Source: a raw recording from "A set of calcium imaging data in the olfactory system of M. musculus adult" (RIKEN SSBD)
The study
In vivo two-photon GCaMP imaging of the adult mouse olfactory system, from sensory neuron cell bodies and their axon terminals to mitral/tufted cell dendrites and cell bodies. The collection was made to compare activity during nasal airflow (natural breathing, artificial sniffing or continuous flow) and during odors at several dilutions.

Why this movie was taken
It is trial 2 at airflow rate 50 (probably mL/min) in field anterior3 of the olfactory bulb; the same field was also filmed at rates 100 and 300. The signal is from mitral/tufted cell dendrites in glomeruli; the GCaMP variant is not recorded. Both panels show the same 509 x 509 µm field. Left: fluorescence in gray (brighter when calcium rises). Right: dF/F against the mean of 0-9 s (black no change; red, yellow, white increasing; blue, cyan decreasing). There are 104 frames, 0.429 s apart, from 0.0 to 44.2 s, with a 3-frame running mean. Stimulus times are not recorded; onset near 13 s is only inferred from sampled trials of the series, and the end is unknown. There is no motion or bleaching correction, and single sniffs cannot be resolved; fast flicker or banding may be aliasing.

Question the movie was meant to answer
Does the calcium signal in mitral/tufted dendrites change during nasal airflow at this rate and, if so, where, when and in which direction?

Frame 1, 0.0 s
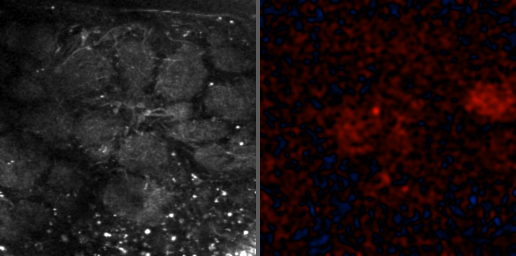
This is the glomerular layer of the mouse olfactory bulb. Each rounded patch of neuropil is a glomerulus, where axons of sensory neurons expressing the same odorant receptor excite the apical dendritic tufts of mitral and tufted cells. The darker gaps between them probably hold unlabelled periglomerular cells, other processes and vessels, while GCaMP-filled dendrites run through some gaps and into the tufts. Spikes and glutamatergic input raise dendritic calcium, and local interneurons can suppress it. In other work, airflow without added odor drove about half of glomeruli, with amplitudes that differed between them, as if mechanosensitivity depends on the receptor (PMC13116878). This trial asks whether the lowest of the three flow rates does so here, in which glomeruli, and in which direction.

The field is in its pre-stimulus state if flow starts near 13 s, and the tufts are not uniformly quiet. One glomerulus at the right edge of the field sits about 14% above its own 0-9 s mean, and a central one about 8%, with the rise filling each outline. That probably reflects spontaneous or breathing-driven input shared by sister cells of one glomerulus. Most other glomeruli are within a few percent of baseline. Bright unresponsive puncta do not share this faint, widespread elevation, so weak neuropil activity explains it better than early bleaching.

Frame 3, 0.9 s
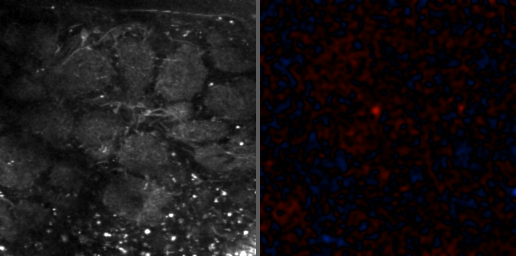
The active glomerulus at the field edge falls silent within a second. Its mitral/tufted tufts lose almost half of their excess calcium by about 0.4 s and reach their pre-stimulus mean by 0.9 s, and the fall spans the whole glomerular outline. That fits the tail of a brief burst shared by sister cells: once sensory or local excitation stops, calcium is pumped out and GCaMP dims over hundreds of milliseconds. The running mean blurs the true decay, and the burst's start was not recorded. The central glomerulus fades too, but keeps a trace of about 3%, and the lower glomerulus at the left edge holds a similar faint excess.

The weak, field-wide elevation also disappears, which slow bleaching would not do. One small spot between the central glomeruli stays about 9% above its mean, so it does not follow the edge glomerulus. The tissue hardly moves at this time, so a separate process with its own calcium is likelier than displacement. Since flow probably has not begun, such transients are the background any airflow response must exceed.

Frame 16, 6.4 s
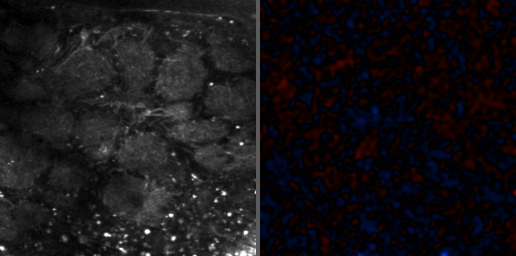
The mitral/tufted tufts stay in a low, slowly wandering resting state, and no glomerulus repeats the earlier edge burst. The central glomerulus loses its faint excess, dips 2-4% below its pre-stimulus mean at about 3.4-4.7 s, then returns to near it, with only a weak patch at its lower margin above the mean at 6.4 s. Much of the field shares a shallower dip and recovery over several seconds. This could reflect slow changes in breathing-driven input or interneuron inhibition, but its broad extent and tiny size fit a small focus change or noise equally well. The early high values also raise the reference mean, making ordinary rest look like a decrease, so this is not evidence of suppression. The recovery argues further against simple bleaching.

The small spot on the dendrites between central glomeruli goes from above to about 6% below its mean near 3.9 s and stays below while its neighbours recover. Sideways movement of the tissue is too small to explain this, so a local calcium fall, or a slight focus change at that process, is likelier.

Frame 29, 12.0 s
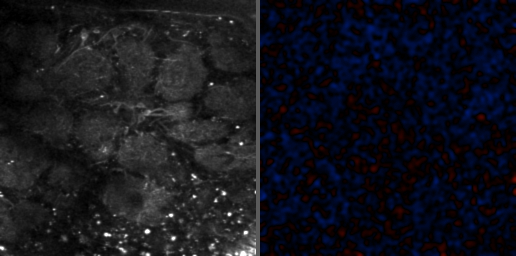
The mitral/tufted tufts pass through brief, weak excitations in different glomeruli, then drift below their pre-stimulus mean before the inferred flow onset. At 7.3 s one glomerulus left of centre rises about 6% across much of its outline and is nearly back by 8.2 s. By then a right-hand glomerulus is faintly active together with a thin streak, probably a dendrite leading into it, while the large lower glomerulus holds a weak excess until about 10.3 s. The lower left-edge glomerulus peaks near 9.0 s and the right-edge one near 9.4 s, each at about 5%. Such staggered timing suggests separate spontaneous or breathing-driven inputs to each set of sister cells, rather than only a common drive.

A shallow rise also spreads across most of the field from about 8.2 s, is greatest near 8.6-9.0 s, and reverses into a broad dip by 11.2-12.0 s, clearest in the upper and right-edge glomeruli. Reduced tonic input or interneuron inhibition could lower dendritic calcium this widely, but the dip also crosses the gaps, so a small focus or brightness change is equally plausible. Unless flow began early, this is not an airflow response, and any later decrease must exceed it.

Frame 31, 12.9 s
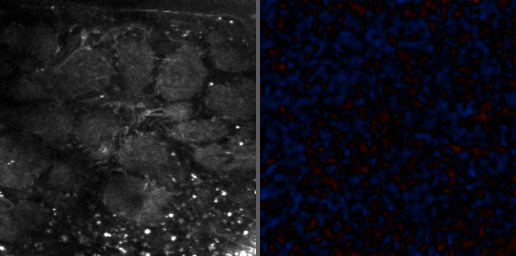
The mitral/tufted tufts remain near rest up to the inferred flow onset, and no glomerulus shows an outline-filling calcium rise. The shallow dip, strongest in the upper glomeruli, weakens slightly but remains patchy and still crosses the gaps between them. It therefore gives no clear sign of sister cells being released from inhibition together, and slow focus or brightness drift explains it as well.

The most persistent local signal is a small excess at the lower margin of a right-hand glomerulus, which spreads a little and fades by 12.9 s, while a thin patch appears in the gap below. These could be single dendrites with local calcium entry, but the first has a decrease right beside it, as expected if a bright process shifted slightly. The running mean also makes brief noise look sustained. If flow is just starting, its effect is not yet visible; receptor activation, synaptic drive and GCaMP's rise would take time to build a detectable signal.

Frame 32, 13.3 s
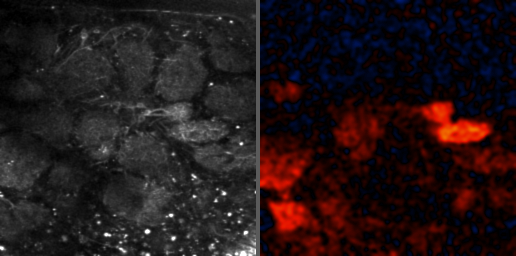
Mitral/tufted tufts in a subset of glomeruli are now clearly excited, the first event above the resting fluctuations and close to the inferred flow onset. Within one frame, dendritic calcium rises most, by about 34%, in two adjoining glomeruli right of centre and by 16-28% in two at the left edge. A central glomerulus and a few others rise weakly. The strong rises fill the glomerular outlines and brighten the raw fluorescence too, as expected if sister cells share receptor-specific input, so a focus shift is unlikely. Flow-driven sensory input, perhaps mechanical, is the probable cause. The same glomeruli start at the same time in repeat trials of this field, which makes a chance breath unlikely, although trace odor in the delivered air could contribute.

The upper glomeruli keep their earlier shallow dip, so this is not new suppression. The early part of the rise grows steadily from the first-scanned to the last-scanned side of the field, so they were probably scanned before the input arrived. Scan order is not the whole story: the right-hand pair leads a left-of-centre glomerulus imaged in the same lines, as expected if strong drive recruits sister cells sooner. The running mean pulls part of the next scan into this frame, so the true onset may be about one frame later.

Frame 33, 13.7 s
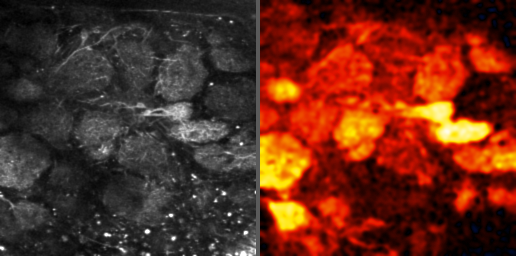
Excitation of the mitral/tufted tufts is now visible across most of the field. The two adjoining right-hand glomeruli and the two at the left edge climb further, the central one and a small left-hand one join them strongly, and dendrites running into the upper of the right-hand pair brighten with their tuft. Calcium therefore rises in the dendrite as well as the tuft, as expected if spikes spread through it.

The upper glomeruli reverse their dip and rise by about 25-35%, so they do receive drive; their apparent lag mostly follows scan order, so this is not good evidence of excitation spreading from one glomerulus to another. The response is graded: one glomerulus at the right edge and the large lower one gain less than 10% beside active neighbours. Such sharp differences argue against a focus shift and suggest that receptor type, or local inhibition, sets each glomerulus's gain. Weak signal in the gaps is probably fine dendrites plus out-of-focus neuropil. Flow-driven input remains the likeliest cause, and no glomerulus is clearly suppressed.

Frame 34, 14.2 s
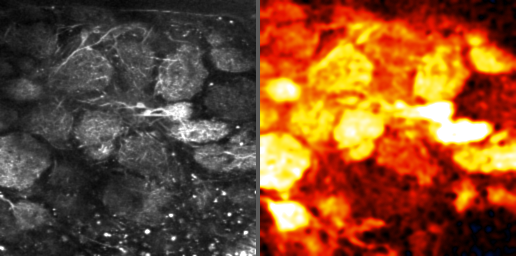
Mitral/tufted tufts across most of the field are still gaining calcium, and the upper glomeruli now respond strongly across their outlines, though the middle one of the three less than its neighbours. The two adjoining right-hand glomeruli and the left-edge pair remain among the strongest, with the small left-hand and central glomeruli close behind, so the rank order largely holds, as expected if receptor-specific input sets each glomerulus's gain. The right-hand pair reaches the top of the dF/F display range, but their raw fluorescence also still climbs. The dendrites entering the upper one of this pair are elevated over a longer stretch, probably from spikes invading them; any travelling wave would be too fast to follow here.

The right-edge glomerulus and the large lower one gain only about 20%, although both contain labelled neuropil. Weak sensory drive or strong local inhibition could explain this, and out-of-focus light may supply part of it. No glomerulus is clearly suppressed. Since the running mean turns an abrupt step into a ramp over about three frames, the true rise may be faster than it looks.

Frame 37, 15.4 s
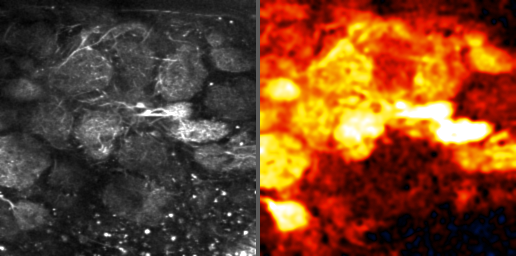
The mitral/tufted response peaks at about 14.6 s and then decays at different speeds in different glomeruli. The upper glomeruli and the left-edge pair gain a little more calcium, hold much of it at 15.0 s, and decline by 15.4 s. The moderately excited glomerulus just below the central one drops fastest, from about 45% to 12% above its pre-stimulus mean, and the middle upper glomerulus loses about half. The right-hand pair and the dendrites entering its upper member, along with the central glomerulus, remain strongly elevated. Their raw fluorescence has nevertheless begun to fall, losing about a fifth of the gain by 15.4 s while the dF/F display is still at or near its ceiling, so they too are decaying rather than held at a plateau.

Such unequal decay argues against a uniform brightness or focus change. Sensory adaptation, presynaptic inhibition of sensory terminals or interneuron feedback could cut weaker drive short, while stronger input or recurrent dendritic excitation prolongs firing in some sister-cell groups, with GCaMP outlasting it. Most tufts remain above rest, so this is partial decay of excitation, not suppression.

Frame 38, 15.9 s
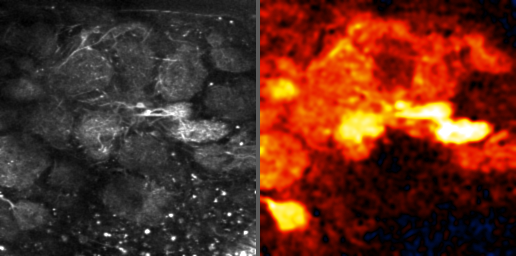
Mitral/tufted tufts are now losing calcium across the field, and the decline is plain even in the most strongly driven glomeruli. The right-hand pair drops partly back into the display range, so its earlier dF/F plateau hid some decay. Dendrites entering its upper member dim along with the tuft, as expected if fewer spikes invade both compartments.

The upper glomeruli and the streaked one at the right edge below the pair fall further but stay above rest. The left-edge pair now separates: its large upper member drops sharply, to about 44%, while the lower one keeps over half of its peak gain, as does the central glomerulus. This unequal decay supports glomerulus-specific drive or feedback, with cell clearance and GCaMP kinetics setting how fast the signal can fall. Sensory adaptation and inhibition remain possible causes. The glomerulus below the central one sits near baseline, and its scattered small decreases look like noise rather than suppression of its tufts.

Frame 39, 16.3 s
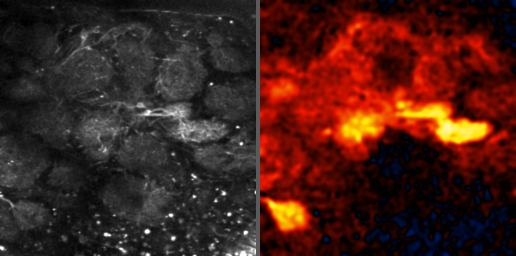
Mitral/tufted excitation keeps fading, and the central glomerulus, which has been losing calcium since about 15 s, drops by another third. Its rise shrinks to bright patches inside the outline, so some tuft branches may stay more active or clear calcium more slowly than their neighbours; uneven labelling or focus could add to this. The small left-hand glomerulus falls steeply, and the upper glomeruli and large left-edge one drop to a weak excess.

The right-hand pair and the dendrites entering its upper member also decline but remain well above rest, while the lower left-edge glomerulus changes least. The field is thus narrowing to a few sister-cell groups, probably those with the strongest remaining drive, as adaptation or inhibition weakens the rest. Small decreases are a little denser in the glomerulus below the central one, but they are speckled, average to no net change, and resemble those across the lower field, so suppression there is not established.

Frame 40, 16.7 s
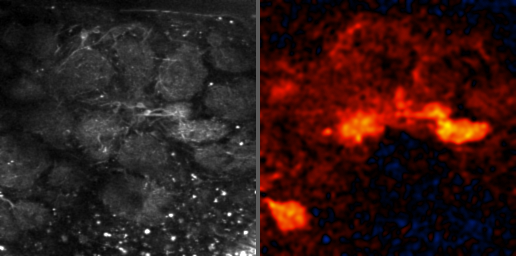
Mitral/tufted tufts continue to lose calcium, leaving the right-hand pair, the central glomerulus and the lower left-edge glomerulus as the main active groups. The upper and large left-edge glomeruli are near rest, and even the lower left-edge one, the slowest to decline in the last step, keeps weakening.

In the right-hand pair, the dendrites lose well over half of their remaining excess within one frame, while the upper and lower tufts each lose about two fifths. Fewer spikes may be reaching the dendrites while synaptic input sustains part of the tuft signal; thin processes also clear calcium quickly, which would give the same difference. The central glomerulus dims as a whole while keeping its bright patches, so uneven labelling, focus or branch strength explains them better than slower clearance in particular branches.

Decreases in the glomerulus below the central one merge into somewhat larger patches. Lateral inhibition could cause this, but they do not fill its outline and similar dips cross the lower field, so suppression remains unproven.

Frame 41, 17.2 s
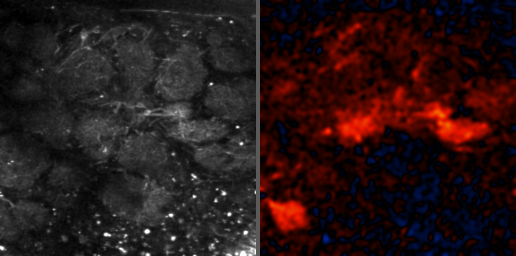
The last strongly active mitral/tufted groups are now losing calcium together, so the excitation is running down even where drive was greatest. The central glomerulus, the right-hand pair and the lower left-edge glomerulus all fall to a moderate excess of about 25-33% within one frame, while still standing clear of their neighbours. In the right-hand pair, the lower tuft drops to about the level of the upper one, so its earlier lead was brief.

The central glomerulus again keeps the same bright patches as it dims, which further favours uneven labelling or branch strength over slow clearance. The upper glomeruli hold only a trace, partly along thin dendrites. If air is still flowing, the tufts are adapting or being inhibited; otherwise drive has ended and GCaMP is decaying.

Small decreases become denser in the glomerulus below the central one and the large lower one, but they average only about 1%, cross gaps and appear elsewhere, so a field-wide brightness change remains as likely as lateral inhibition.

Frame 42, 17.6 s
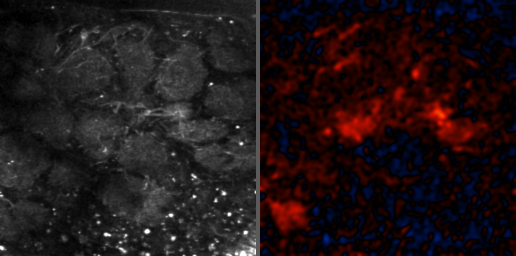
The mitral/tufted response is close to running out, and the lower tuft of the right-hand pair now loses calcium fastest. It drops to a weak excess across its outline, while the upper tuft keeps a compact bright focus near its junction with the lower one. That reverses their order of a second ago, so the two members decline on different schedules. The dendrites entering the upper tuft have faded almost to rest, so the remaining focus is probably a few branches with residual activity or slow calcium clearance. The same focus outlasts the rest of the tuft in repeat trials, and sideways movement of the tissue is too small to create it.

The central and lower left-edge glomeruli still fill much of their outlines. A small spot at the margin of an upper glomerulus holds its signal, about 20% above its mean, as the tissue around it fades, probably a single process with its own activity.

Weak decreases now also appear around the upper right glomeruli and gaps, which favours a field-wide brightness change or noise over lateral inhibition of particular glomeruli.

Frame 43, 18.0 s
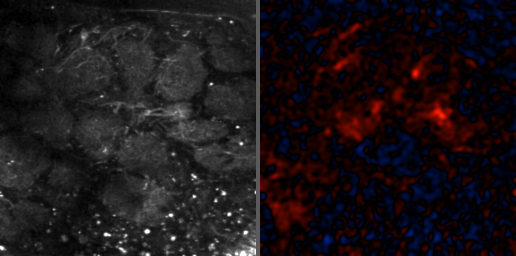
Mitral/tufted tufts have now lost most of the shared excitation. The central and lower left-edge glomeruli fall to a weak, patchy excess of about 9%, and the lower tuft of the right-hand pair is almost at rest. About three and a half seconds after the peak, calcium clearance has nearly caught up with whatever drive remains.

What persists is mostly small or linear: the focus in the upper right-hand tuft, the spot at the upper glomerulus margin and streaks along dendrites in the upper left. The spot and streaks barely dim while nearby tufts decay. The foci stand more than 20% above their means, far beyond what the tiny drift of the field could produce, so a few processes with sustained activity or slow calcium clearance are likelier than displacement.

In the glomerulus below the central one, decreases join into a broader patch over much of its outline. This makes local suppression, perhaps by lateral inhibition, more credible than in the last note, but the dip is only about 3% and similar ones lie elsewhere, so it must persist to be convincing.

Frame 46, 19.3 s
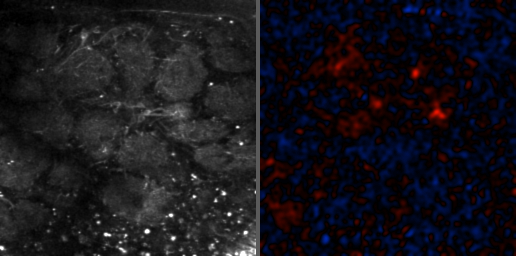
The mitral/tufted response is now nearly over. The lower tuft of the right-hand pair loses its outline-wide excess by about 18.9 s. The central and lower left-edge glomeruli keep a faint, patchy signal that falls more slowly, so either weak drive or the tail of calcium clearance remains.

Compact foci in the upper right-hand tuft, at the upper glomerulus margin and on the dendrites beside the central glomerulus outlast their surroundings, but they decay too: the tuft focus falls from about 24% to 15% and the margin spot from 23% to 18%. This gradual fall, and the return of the same foci in repeat trials, fits processes that clear calcium slowly or keep weak drive. Fine paired increases and decreases along the bright line at the field's upper border do show slight movement, but it is too small to make the foci. In the upper-left glomerulus the streaks and a weak patch of tuft around them hold steady at a few percent above rest, so no renewed input is evident.

The dip in the glomerulus below the central one persists at about 4%, but shallow decreases also cross neighbours, gaps and the field's upper edge. Part of it is therefore a field-wide change in brightness, and a broad loss of tonic drive remains possible.

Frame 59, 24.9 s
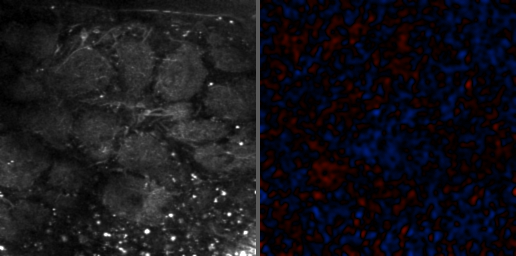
Mitral/tufted tufts have returned to near rest, and no shared excitation follows. By 20.2 s the upper-left glomerulus has lost its weak patch and the central glomerulus nearly all of its excess, while the lower left-edge one fades over the next second. At the highest flow rate the same tufts stay excited until about 23-24 s, so air was probably still flowing here, and the tufts fell silent through adaptation or inhibition rather than because the stimulus stopped.

The foci in the upper right-hand tuft and at the upper glomerulus margin weaken together at 21.0 s; the tuft focus partly recovers by 22.7 s, and both are nearly gone by 24.9 s. Drift of the field is too small to explain this, so brief weak input to these branches is likelier. A small glomerulus just inward of the left-edge pair shows a faint excess that grows from 24.0 s.

The glomerulus below the central one stays 3-5% below its mean throughout, and the lower lobe of the central glomerulus dips deeper, to about 9% at 24.0 s, before both begin to recover. Tissue that barely responded falls by only about 1%, so in the lobe local inhibition or lost tonic drive is credible, and the lobe dips in the repeats too. In the glomerulus below, the repeats barely exceed the field-wide fall, so a general brightness change, perhaps from blood flow, explains more of it.

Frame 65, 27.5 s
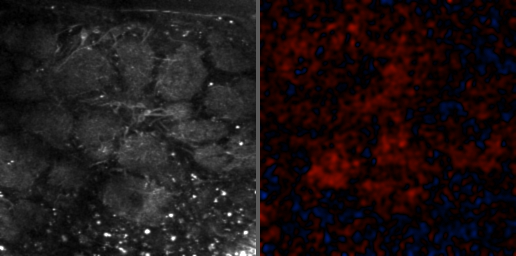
Mitral/tufted tufts of the small glomerulus inward of the left-edge pair now become active ahead of the rest. Their faint excess from 24.0 s grows across the outline from 25.3 s, reaches about 15% at 26.2-27.0 s, and weakens by 27.5 s. This slow build is no repeat of the abrupt shared excitation at 13 s. It is unlikely to be chance input, because the same glomerulus rises at about this time in the repeat trials. It begins just after flow probably ended, judged from the highest-rate trial in which the tufts fall silent at about 23-24 s, so a delayed rebound after flow, or the return of normal nasal input, is likelier.

A much weaker rise spreads over most of the field from 25.7 s. The glomerulus below the central one crosses from dip to excess at about 26 s and stands nearly 8% above its mean by 27.5 s, when an upper glomerulus is about as high. Returning tonic drive or relief from inhibition could lift these tufts, but the rise crosses gaps, so a general brightness change may contribute. The reversal makes a lasting focus shift a poorer explanation for the earlier dip. The upper right glomerulus and much of the lower field stay slightly below their means, so the change is not uniform. Without recorded flow times, an off-response remains an inference.

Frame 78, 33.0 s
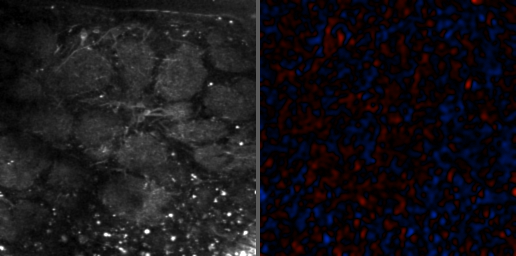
Mitral/tufted tufts of the glomerulus below the central one, earlier below their mean, now hold a clear excess. Their calcium stays about 7-9% above the mean from the start of the interval, peaks and fills most of the outline near 30.0 s, falls to half by 31.3 s and is almost gone at 32.2 s. A rise here at this time recurs in repeat trials at this flow rate, so it is probably tied to the stimulus rather than spontaneous. Relief from inhibition or returning drive after flow could produce such a modest rebound; which one, the movie cannot tell.

The small glomerulus inward of the left-edge pair weakens by 29.2 s, brightens again at 30.0-30.5 s as this neighbour peaks, then decays with it, so the two may briefly share input. A left-of-centre glomerulus rises about 7% at 28.3-28.8 s and settles within a second. The large lower and middle upper glomeruli gain a weaker excess. Others fade meanwhile, which argues against a uniform brightness drift.

By 33.0 s the tufts are near rest, with shallow decreases crossing glomeruli and gaps. Paired increases and decreases on the bright upper-left dendrites reflect slight displacement, less than a micrometre by now. No shared excitation like that at 13 s recurs.

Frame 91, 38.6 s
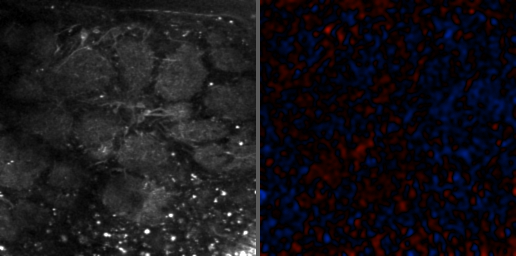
Mitral/tufted dendrites in the lower lobe of the central glomerulus now show a local calcium transient of their own. It starts as a short streak by 36.9 s, brightens into a compact patch about 14% above its mean at 37.8 s and is fading at 38.6 s. No clear paired decrease flanks it, and the slight drift of the field would give only about 1% here, so a real calcium rise is likelier than displacement. Because the rest of the glomerulus does not follow, one cell's branches, or a local group of synapses, were probably excited, rather than all its sister cells.

Just before this, the streaked glomerulus at the right edge has its own brief transient, rising from 35.6 s to about 8% at 36.5 s and gone by 37.8 s. The glomerulus below the central one regains a weak excess at about 34.8-36.9 s, then loses it, while the small glomerulus inward of the left-edge pair is faintly elevated near both ends of the interval. These probably reflect spontaneous or breathing-driven input. By 37.8-38.6 s, tufts in the right-hand glomeruli sit shallowly below their means, but the gaps do too, so drift is as plausible as inhibition. No shared excitation appears.

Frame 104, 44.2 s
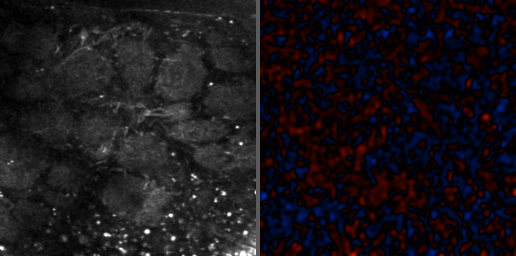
Mitral/tufted tufts end the recording near rest, with only weak, local activity. The branch transient in the central glomerulus's lower lobe fades by 40.3 s, and a faint excess of a few percent returns there from about 42.5 s to the end, so the same branches may be recruited again. A narrow patch at the edge of the upper right glomerulus builds from 40.3 s, is greatest at 41.2-42.0 s and is nearly gone by 42.9 s, while the rest of that tuft does not follow. It lies along a margin where the field's slow drift alone would add a few percent, so movement probably supplies part of it and local input to a few branches the rest. The large lower glomerulus, weakly responsive at 13 s, holds an excess of about 2% to the end, perhaps spontaneous or breathing-driven. The right-hand tufts and gaps stay shallowly low, still compatible with drift.

Overall, this trial shows one brief, graded calcium increase across most glomeruli, starting near 13.3 s and largely over by 20 s. Its timing recurs in repeat trials of this field, so the airflow stimulus, with any trace odor it carries, is a far likelier cause than a chance breath. A shallow dip to about 24 s in the central glomerulus's lower lobe, and a weak late rise at 25-31 s in a few glomeruli, also recur and may be suppression and a delayed rebound. No strong, widespread suppression is established.

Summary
Each glomerulus pools input from sensory neurons sharing an odorant receptor and passes it to the dendritic tufts of its mitral/tufted cells, where excitation raises calcium and local interneurons can limit it. Before 13 s the tufts rested, apart from weak transients and a right-edge glomerulus already active at 0.0 s and silent by 0.9 s. From 13.3 s, calcium rose in a subset of glomeruli, and by 14.2 s across most of the field; much of that apparent spread follows scan order. Gain differed sharply: the right-hand pair exceeded the 150% display range, while the large lower glomerulus rose only about 20%. The response peaked near 14.6 s, then decayed unevenly. At 16.3 s the right-hand pair with its entering dendrites, the central glomerulus and the lower left-edge one remained most active, and little was left by 20 s. Adaptation or inhibition probably ended it, with GCaMP decay prolonging the tail. Later changes were weak: the glomerulus below the central one and the central one's lower lobe sat below their means until about 25 s, and a few glomeruli then rose by up to 15% at 25-31 s.

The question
The movie largely answers this. Mitral/tufted dendritic calcium increased in most glomeruli, from 13.3 s (13.3-14.2 s frames), peaked near 14.6 s and was largely gone by 20 s (15.4-20.2 s). The rise filled glomerular outlines, reached entering dendrites and brightened raw fluorescence, so it was real excitation. It was strongest in the right-hand pair, left-edge pair, small left-hand and central glomeruli, several of which reach the display ceiling and so cannot be ranked exactly. The same pattern starts at the same time in the three other trials at this rate and in trials at 100 and 300, so it is locked to the stimulus rather than to a chance breath; trace odor in the air is not excluded. In the trial at 300 the tufts stay active until about 23-24 s, so flow probably lasted that long and the response at rate 50 faded while air still flowed. No strong, widespread decrease was seen. The weak late rise also recurs and may be a delayed response to flow ending, but without recorded flow times that is an inference.

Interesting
1. Glomeruli differed in duration as well as amplitude: the one below the central glomerulus had lost about three quarters of its rise by 15.4 s and was at rest by 16.3 s, when the central one was still well above it. Receptor-specific drive or feedback inhibition could set this; after long odor exposure, habituation of glomerular responses was traced to weaker peripheral input (PMC4585128). I am confident of the difference, not its cause. Imaging sensory terminals at the same flow would separate input from bulb processing.

2. The glomerulus below the central one and a small one inward of the left-edge pair rose by about 9% and 15% at 26-30 s, and do so in every trial opened at this rate. This could be rebound after flow ends, or returning nasal input. Confidence is good that it is stimulus-linked and low for the mechanism. The dip before it is less certain: unresponsive tissue dims by about 1% too, and only the central glomerulus's lower lobe clearly exceeds that in the repeats. Recording flow and respiration, and local GABA receptor block, would test it.

3. Dendrites in the central glomerulus's lower lobe brightened alone around 37.8 s. This could be branch-specific input. Confidence is moderate, because the measured drift of the field is too small to produce it. Faster imaging of sparsely labelled cells with a calcium-insensitive marker would settle it.

